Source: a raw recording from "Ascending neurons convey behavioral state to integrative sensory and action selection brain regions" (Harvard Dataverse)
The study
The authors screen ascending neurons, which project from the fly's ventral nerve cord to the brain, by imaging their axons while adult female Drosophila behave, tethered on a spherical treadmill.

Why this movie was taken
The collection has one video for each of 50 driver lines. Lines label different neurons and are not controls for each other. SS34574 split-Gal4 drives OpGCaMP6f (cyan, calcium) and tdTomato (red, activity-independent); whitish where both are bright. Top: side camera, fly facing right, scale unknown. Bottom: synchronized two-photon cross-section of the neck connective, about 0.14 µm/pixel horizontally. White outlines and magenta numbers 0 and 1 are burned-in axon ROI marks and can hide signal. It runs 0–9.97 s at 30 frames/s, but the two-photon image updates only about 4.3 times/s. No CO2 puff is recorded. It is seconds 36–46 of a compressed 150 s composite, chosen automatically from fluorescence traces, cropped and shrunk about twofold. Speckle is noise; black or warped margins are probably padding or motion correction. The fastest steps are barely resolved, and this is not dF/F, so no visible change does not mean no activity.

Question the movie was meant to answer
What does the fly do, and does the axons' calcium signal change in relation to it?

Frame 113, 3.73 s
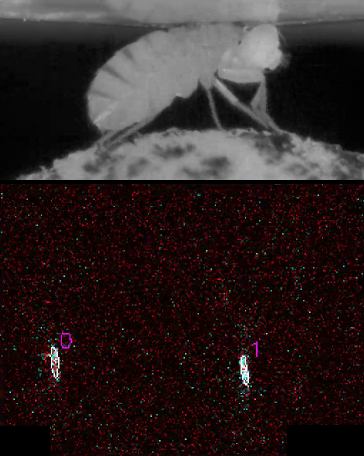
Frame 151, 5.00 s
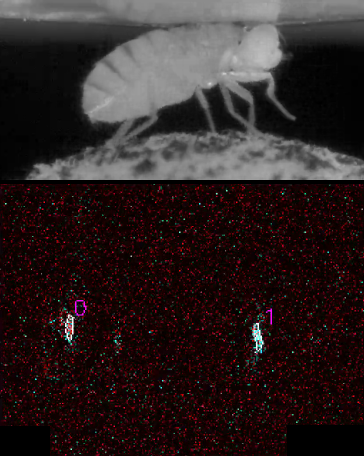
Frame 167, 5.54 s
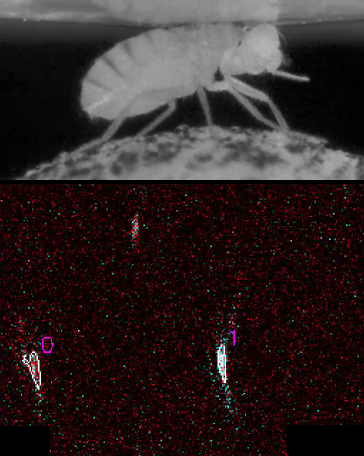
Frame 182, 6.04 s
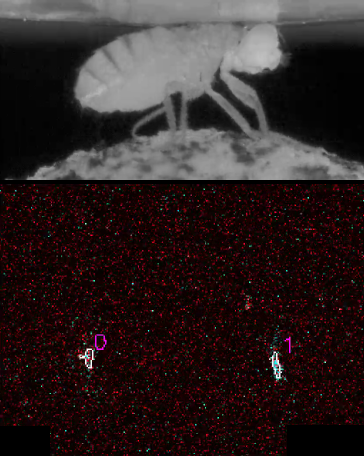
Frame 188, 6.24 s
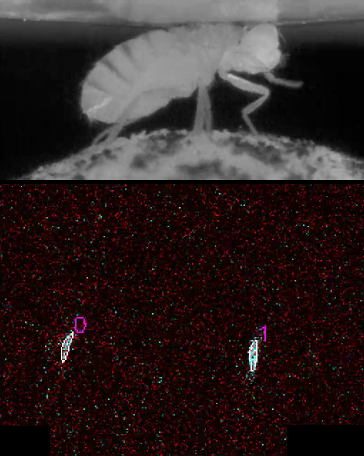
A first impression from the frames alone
One axon of the pair switches to a lasting high-calcium state after one walking onset, while its partner does not. Seen: before about 3 s the two axons carry similar proportions of OpGCaMP6f and tdTomato. From 3.1-3.5 s axon 1 becomes rich in OpGCaMP6f and mostly stays so through walking, reaching, pulling and the stand at 7.33-7.77 s. The notes put its tdTomato only about a tenth higher. The OpGCaMP6f-rich haze and tails beyond the outline (for example at 5.40 and 8.90 s) show the same bias, so the outline alone does not create it. Known: a single brief event should fade within seconds at most, so a signal held for over 6 s needs continued firing, repeated events or slow calcium clearance. Inference: axon 1 may report a lasting one-sided state such as arousal, a postural load or a turning bias rather than individual steps. The two outlines may also be different cell types rather than a left-right pair.

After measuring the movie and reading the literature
One of two nerve fibres brightens for seconds
In one walking fly (one excerpt), one of two marked nerve fibres running from nerve cord to brain became brighter in calcium signal at about 3 seconds and stayed above its earlier level, while the other did not; whether this follows turning, effort or a lasting state cannot be told from ten seconds.

Ascending neurons tell the fly's brain what the body is doing. Here two such axons are seen in cross-section while one fly walks. The first reader saw axon 1 become rich in calcium indicator after about 3 s and stay so, and proposed a lasting one-sided state.

The brightening is real: 1 axon of 2, one rise, one fly. Green inside axon 1 goes from 130 to 188 grey levels while the activity-independent red rises 8%. The ring outside the burned-in outline agrees: green 6.4 to 11.5, red flat. In 29 of 29 later samples the summed green minus red exceeds its earlier maximum. Outline size and red signal do not predict it. Axon 0 shows no lasting change in that measure, though its green inside also rises somewhat and it brightens briefly near 4-4.5 and 9 s.

Two details need correcting. This is not a walking onset: the ball already moved before 3 s, more slowly. And the level is not flat: it falls by more than half by 6.2-7.2 s and recovers, without reaching its earlier mean. The stand lasts about 0.4 s, too short to show persistence.

The cause is open. At 3 s, faster forward walking and the longest one-direction ball-roll run of the excerpt begin together. Roll smoothed with a 0.95 s half-life, the longest in the authors' models, predicts the summed signal as well as a step does (cross-validated 0.73 against 0.68). But with a 0.5 s half-life it falls to 0.41; the inside-only measure gives roll 0.66 and step 0.67; after 4.4 s roll predicts little; and axon 1 rises after only 5 of 9 such runs, 3 of 6 later on. After 4.4 s signed roll still correlates with the sum (r about 0.56) but less surely inside the outline. I therefore keep a direction-biased locomotor signal only as the likeliest guess, about 40%, with vigour and a lasting state at about 25% each. Axon 0 rising after 5 or 6 of 6 opposite runs is a post hoc hint of a turning pair that regression does not support.

The excerpt was picked automatically from the fluorescence traces, which favours large changes, so its frequency is unknown. The image is one optical plane, motion-corrected, display-scaled and compressed; flat red makes these unlikely causes, but grey levels are not dF/F. No second movie of this line exists; 1 of 4 other lines shows a comparable rise, in a fly that looks stationary.

The source paper already reports ascending pairs whose activity difference follows ball yaw or roll, with SS51046 as example; SS34574 is not named in the text searched. Similar one-sided signals are known for DNa01 and five descending types. What remains is one undescribed episode. The full trial with measured yaw and roll would settle it.

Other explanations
1. Lasting one-sided state (arousal, load), about 25%. For: a step fits as well as roll overall and better at half-lives of 0.5 s or less; the level never returns to its earlier mean. Against: it falls by more than half by 6.2-7.2 s and recovers; only one switch; the ~0.4 s stand follows a roll burst and is too short to test persistence.
2. Undirected vigour with axon 1 more responsive or expressing more indicator, about 25%. For: forward flow 7.4 vs 2.4 px/frame at the rise; axon 0 also brightens briefly; axon 1 rises after 3 of 4 fast-forward runs. Against: 1 of 2 of those after 4.4 s; speed CV 0.54 vs upward roll 0.73; after 4.4 s speed and forward predict nothing in the sum (CV -0.46, -0.94).
3. Two different cell types rather than a left-right pair: compatible with all; untestable here. A post hoc hint of opposite tuning: axon 0 rises after 5 of 6 (sum) or 6 of 6 (inside) downward runs, axon 1 after 2 of 6; but regressions show no such tuning in axon 0 (R2 at most 0.04).
4. Focus, motion, outline or display artefact, under 5%: red flat, ring outside the outline shows the rise.
5. Integration longer than indicator decay (as in the paper's PE-ANs), about 5%: half-lives 0.95 and 1.5 s fit alike (CV 0.73, 0.74), so not needed, not excluded.

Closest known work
Nearest: PMC10076225 (opened by passages and record). Same: unequal activity within an AN pair linked to ball roll (SS51046), slow decay modelled. Differs: SS34574 not discussed; mirror tuning shown there, not here. Left as new: only this single-fly SS34574 episode.
PMC6197219 (opened by passages): events in one DNa01 axon only go with turns to that side. Same preparation; differs: descending neurons, GCaMP6s.
PMC12778575 (opened by passages): right-left differences in five descending types follow rotational velocity; lateral and rotational velocity highly correlated. Differs: descending.
PMC12279373 (abstract opening only): one descending type predicts sustained low-gain steering.
PMC10168698 (abstract opening only): brain-wide walk and turning activity.

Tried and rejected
Roll as an event-by-event trigger of axon 1: 5 of 9 rises, not supported. First ball-flow windows crossed the black panel border and were discarded (replaced). Low-minus-high row flow as a yaw proxy: no correlation with axon 1 (|r| <= 0.14), but the strips are too close, so yaw is untested. First model comparison script failed (rerun as 32). Two literature searches returned mostly unrelated papers.

